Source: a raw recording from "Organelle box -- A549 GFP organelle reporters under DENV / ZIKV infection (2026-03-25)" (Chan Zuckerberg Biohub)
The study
Live A549 human lung adenocarcinoma cells, each well carrying one GFP-tagged organelle marker (NPM1, H2BC21, ACTB, SLC3A2 or G3BP1), were imaged in 3D every 6 h on a spinning-disk confocal. Conditions were two uninfected wells, Dengue virus and Zika virus.

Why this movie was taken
It is one field of the Zika well D4, one of nine Zika fields with this marker; uninfected (A4, B4) and Dengue (C4) fields share its layout and contrast. It was not chosen for what it shows and may be uneventful. Left: GFP-SLC3A2, a plasma-membrane marker, as a maximum projection that may not span the cells' whole depth (gamma 0.7; brightest parts can saturate). Right: label-free phase reconstructed from brightfield, one plane. Scale 0.353 µm per pixel. Only four frames, at 0, 6, 12 and 18 h after the first; filming began a few hours after virus was added, dose not given. No channel reports which cells are infected. Cells can move, divide or detach unseen between frames. Bleaching, drift and focus are uncorrected. Fields of one well may overlap and are not independent replicates.

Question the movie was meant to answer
Do the plasma-membrane marker, cell shape and cell cover change over 18 h in a Zika-exposed well, and if so, how?

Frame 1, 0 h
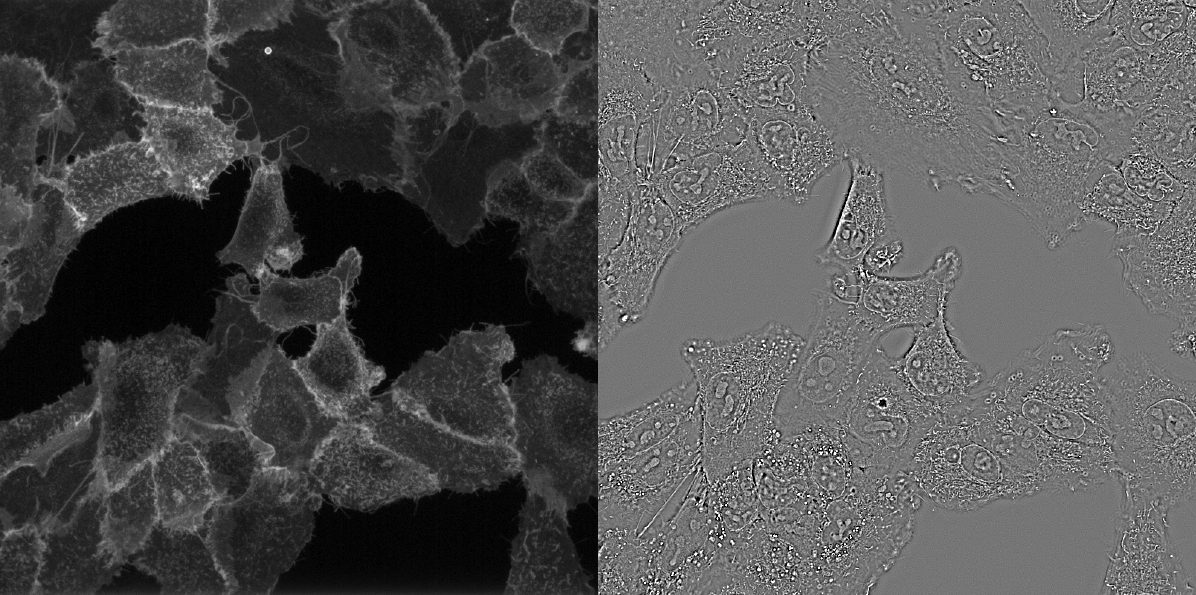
These A549 cells are an epithelial-derived lung cancer line that forms loose sheets, and they carry GFP on SLC3A2 (CD98hc). This single-pass glycoprotein escorts amino-acid exchangers such as LAT1 to the cell surface and, in other work, supports integrin signalling, so the tag traces the membrane used for feeding, adhesion and movement. Zika virus enters by endocytosis and replicates on the ER. A first cycle typically takes about a day, so the experiment asks whether that internal takeover reaches the cell surface, shape or attachment.

For now the cells look well attached and active. SLC3A2 marks cell borders, where two membranes meet, and fine dots and short ridges over the cell tops, probably microvilli and small folds. Short filopodia fringe the free edges. A chain of narrower cells spans the bare gap between two sheets, with long, curling membrane threads at its upper end that could be retraction fibres or tethers left by moving or recently divided cells. Phase shows spread cells with intact nuclei and distinct nucleoli; some in the lower sheet are packed with round granules, possibly lipid droplets or vesicles. Marker level differs greatly between neighbours, with a broad, flat cell especially dim. Expression and thickness could explain this, so neither dimness nor granules identifies infection.

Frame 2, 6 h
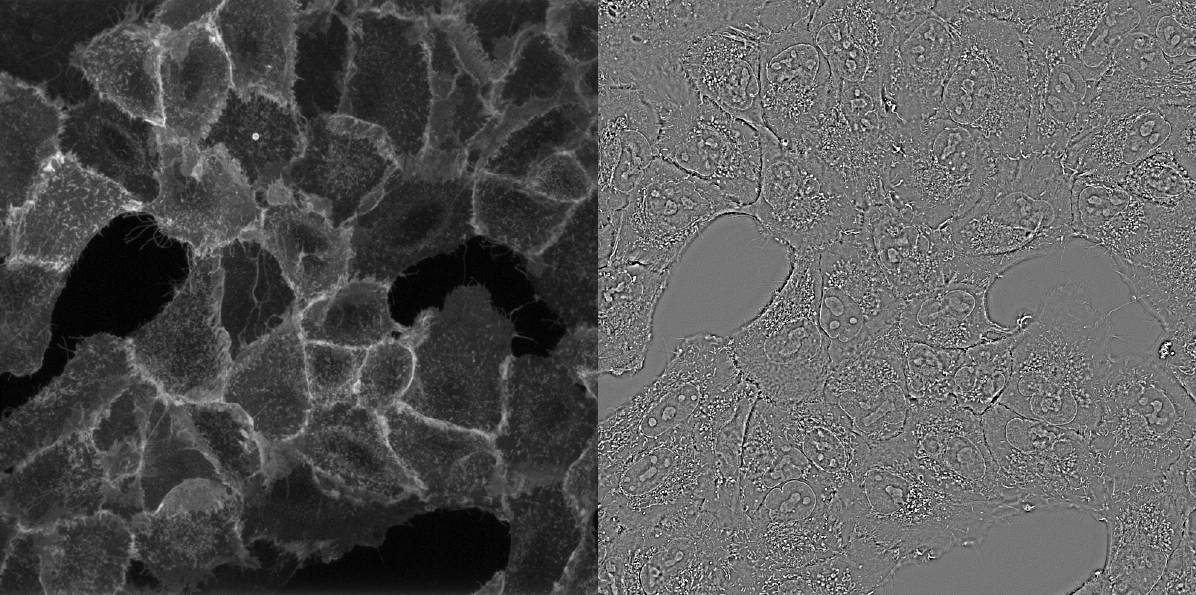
The two sheets have joined across most of the bare gap: these A549 cells are still crawling, spreading and making contacts. The former chain is now embedded in a continuous bridge, leaving two smaller holes beside it, and the lower gap has also narrowed. Actin-driven protrusion probably powers the closure. A cell beside the right-hand hole extends a broad, very thin lamella into it, faint in phase, while long filopodia or retraction fibres fringe the left-hand hole. Division may have added cells: two small neighbours below the bridge share a straight border and could be sisters, but no mitosis was caught.

SLC3A2 now outlines more continuous borders where cells meet, probably because apposed, upright or overlapping membranes stack signal there, without needing more protein. Long threads cross a dim cell in the bridge, possibly neighbours' tethers. Nuclei and nucleoli look intact, and there is no widespread rounding or loss. Any infection present has not stopped closure, but whether it has slowed it needs the uninfected fields.

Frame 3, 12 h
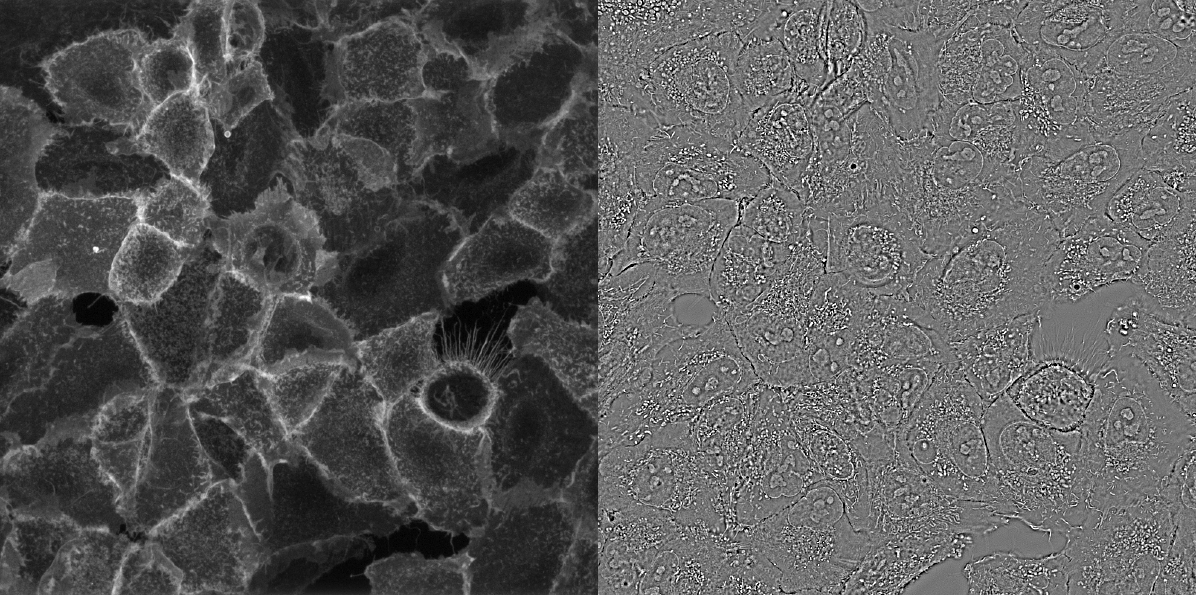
The A549 sheet keeps closing: the left-hand hole has shrunk to a small opening, the right-hand one is smaller and the lower gap is now a narrow, uneven slit. Continued crawling and spreading probably do most of this, perhaps with new cells from division.

One cell beside the right-hand hole behaves differently. It is compact and strongly rimmed by SLC3A2, with a fan of straight fibres reaching into the space where the thin lamella lay. It may be that cell, pulled in while its adhesions held the membrane out as retraction fibres. Mitotic rounding would fit, but phase shows no clear chromosome plate, so stress or early detachment remains possible. Its dark centre probably means its top lies above the projected depth, rather than marker loss.

Other smaller, domed cells with bright margins, including an adjacent pair above the left-hand hole, may be recent daughters or simply crowded. Most cells remain attached with visible nuclei, so one rounded cell is not evidence of Zika damage.

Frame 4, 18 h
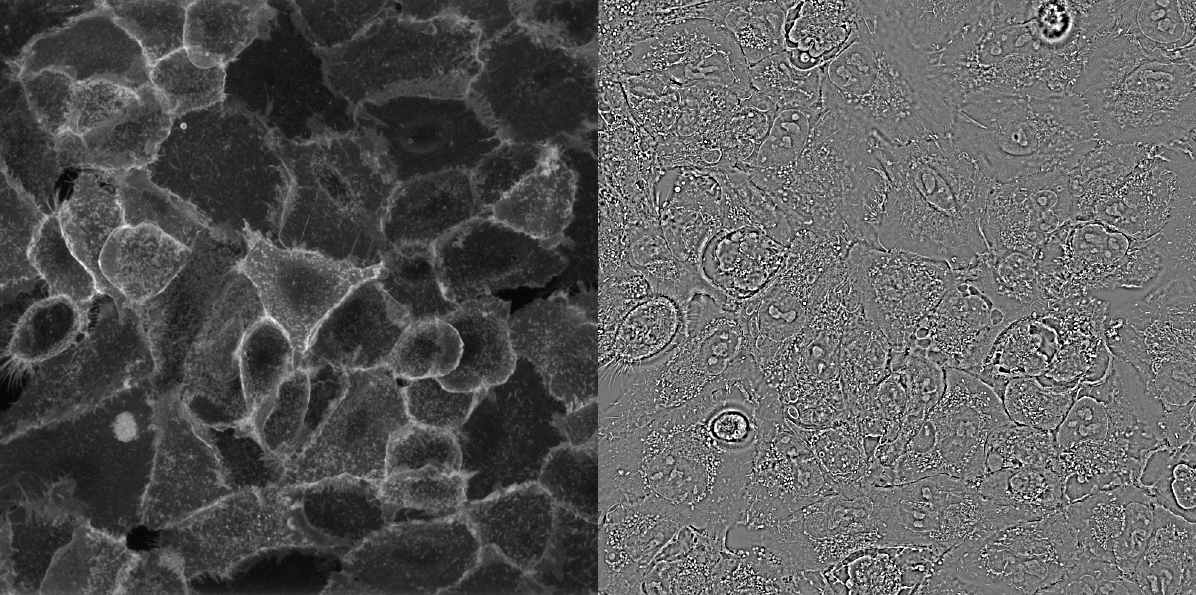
The A549 sheet is now nearly confluent, with less than 1% of the field bare: cells have filled the lower slit, the left-hand hole is no longer recognisable and the right-hand one is a narrow slit. Closure isn't one-way, though. A ragged crack between cells well to the side of the lower slit has widened to a pore of about 50 µm². At the left edge a cell has drawn in to a strongly SLC3A2-rimmed oval fringed by fibres, with small bare spaces nearby, so retraction, perhaps for mitosis or from stress, may reopen cover locally, although the outermost space could have moved in from beyond the field.

The earlier rounded cell's place now holds two overlapping domed cells. They could be its daughters, which would favour mitosis, but six hours leaves their identity open. More cells are compact and sharply bordered, several in close pairs, as expected from division and crowding. Others bulge strongly in phase, including at the upper edge and near the filled slit. The latter is almost dark in SLC3A2, yet phase shows a thick granular cell, so its top probably lies outside the projection; it is neither a hole nor proof of marker loss.

Phase newly shows two small, refractile round bodies, one matching a blurred SLC3A2-positive disc, probably dying cells or large fragments lying on the sheet. SLC3A2 still outlines most cells and most remain attached, so this field shows no widespread cytopathic effect, and scattered rounding alone cannot be attributed to Zika.

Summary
SLC3A2 escorts amino-acid exchangers to the surface of these A549 cells and, in other work, supports integrin signalling, so its tag traces the membrane used for feeding, adhesion and movement. Zika replicates inside on the ER, and any effect on the surface would be indirect.

At 0 h two sheets face a wide bare gap, linked by a chain of narrow cells. By 6 h the sheets have joined around that chain, with a thin lamella and fine fibres at the remaining edges; by 12 h only small openings remain, and by 18 h the layer is nearly confluent. Bare area falls from about 20% to 8%, 1% and under 1%. Crawling and spreading probably drive closure, with division likely contributing. As cells crowd, more become compact, domed and sharply bordered by SLC3A2, while some broad, flat cells persist. Some round up: one beside the right-hand hole at 12 h, one at the left edge at 18 h. Two refractile bodies at 18 h are probably dying cells or fragments. Most cells stay attached, with SLC3A2 at their borders.

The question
Partly. All three features change, but none of the changes points to Zika. Net cell cover rises at every step, although one crack between cells widens into a small pore by 18 h. The gap edges advance about 1 µm/h over the first 12 h, against roughly 0.3–0.8 µm/h in four fields from the two uninfected wells, which also close; starting density differs, so this shows no obvious slowing rather than a speed-up. Cell shape shifts from spread or elongated at 0 h towards more compact, domed cells at 12 and 18 h. SLC3A2 forms more continuous borders from 6 h, and its projected signal over covered area ends about 20% higher, against about 10–20% in the uninfected fields; crowding and stacked membranes could explain both. Widespread rounding, detachment or marker loss is not seen by 18 h. That fits other A549 work, where Zika-induced rounding began to lower impedance only about 24 h after infection and detachment was complete near 60 h (PMC9431523). Infection might be sparse, early or mild here, and only an infection stain could link a cell's shape to virus.

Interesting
1. Rounded cells keep a fan of straight fibres (12 and 18 h), and two domed cells occupy the first one's place six hours later. In other cells, daughters respread along such fibres (PMC7614879), but cells detaching in interphase leave them too (PMC10165398). Uninfected fields show the same fringed, rounded cells, one with a metaphase-like plate and one in apparent anaphase, so rounding need not be viral. Mitosis is plausible, moderately sure; no plate is clear here, so stress remains possible. Test: image every 5 min with a chromatin marker and a death dye, then stain for Zika envelope.

2. Broad, flat cells often look dim in SLC3A2 and compact ones bright. Spreading may dilute a similar amount of protein, or expression may differ. The pattern is an impression, with exceptions such as domed cells whose centres look dark because their tops probably lie outside the projection. Test: integrate signal through full cell depth, with a second membrane dye and CD98 antibody, in a single-cell clone.

3. Domed cells overlap neighbours at 18 h, and long threads cross a dim cell at 6 h. Crowded A549 cells may climb over one another and leave membrane tethers. Overlap is likely; the threads' origin is a guess. Test: 3D imaging of mixed, differently labelled cells, with and without Zika.

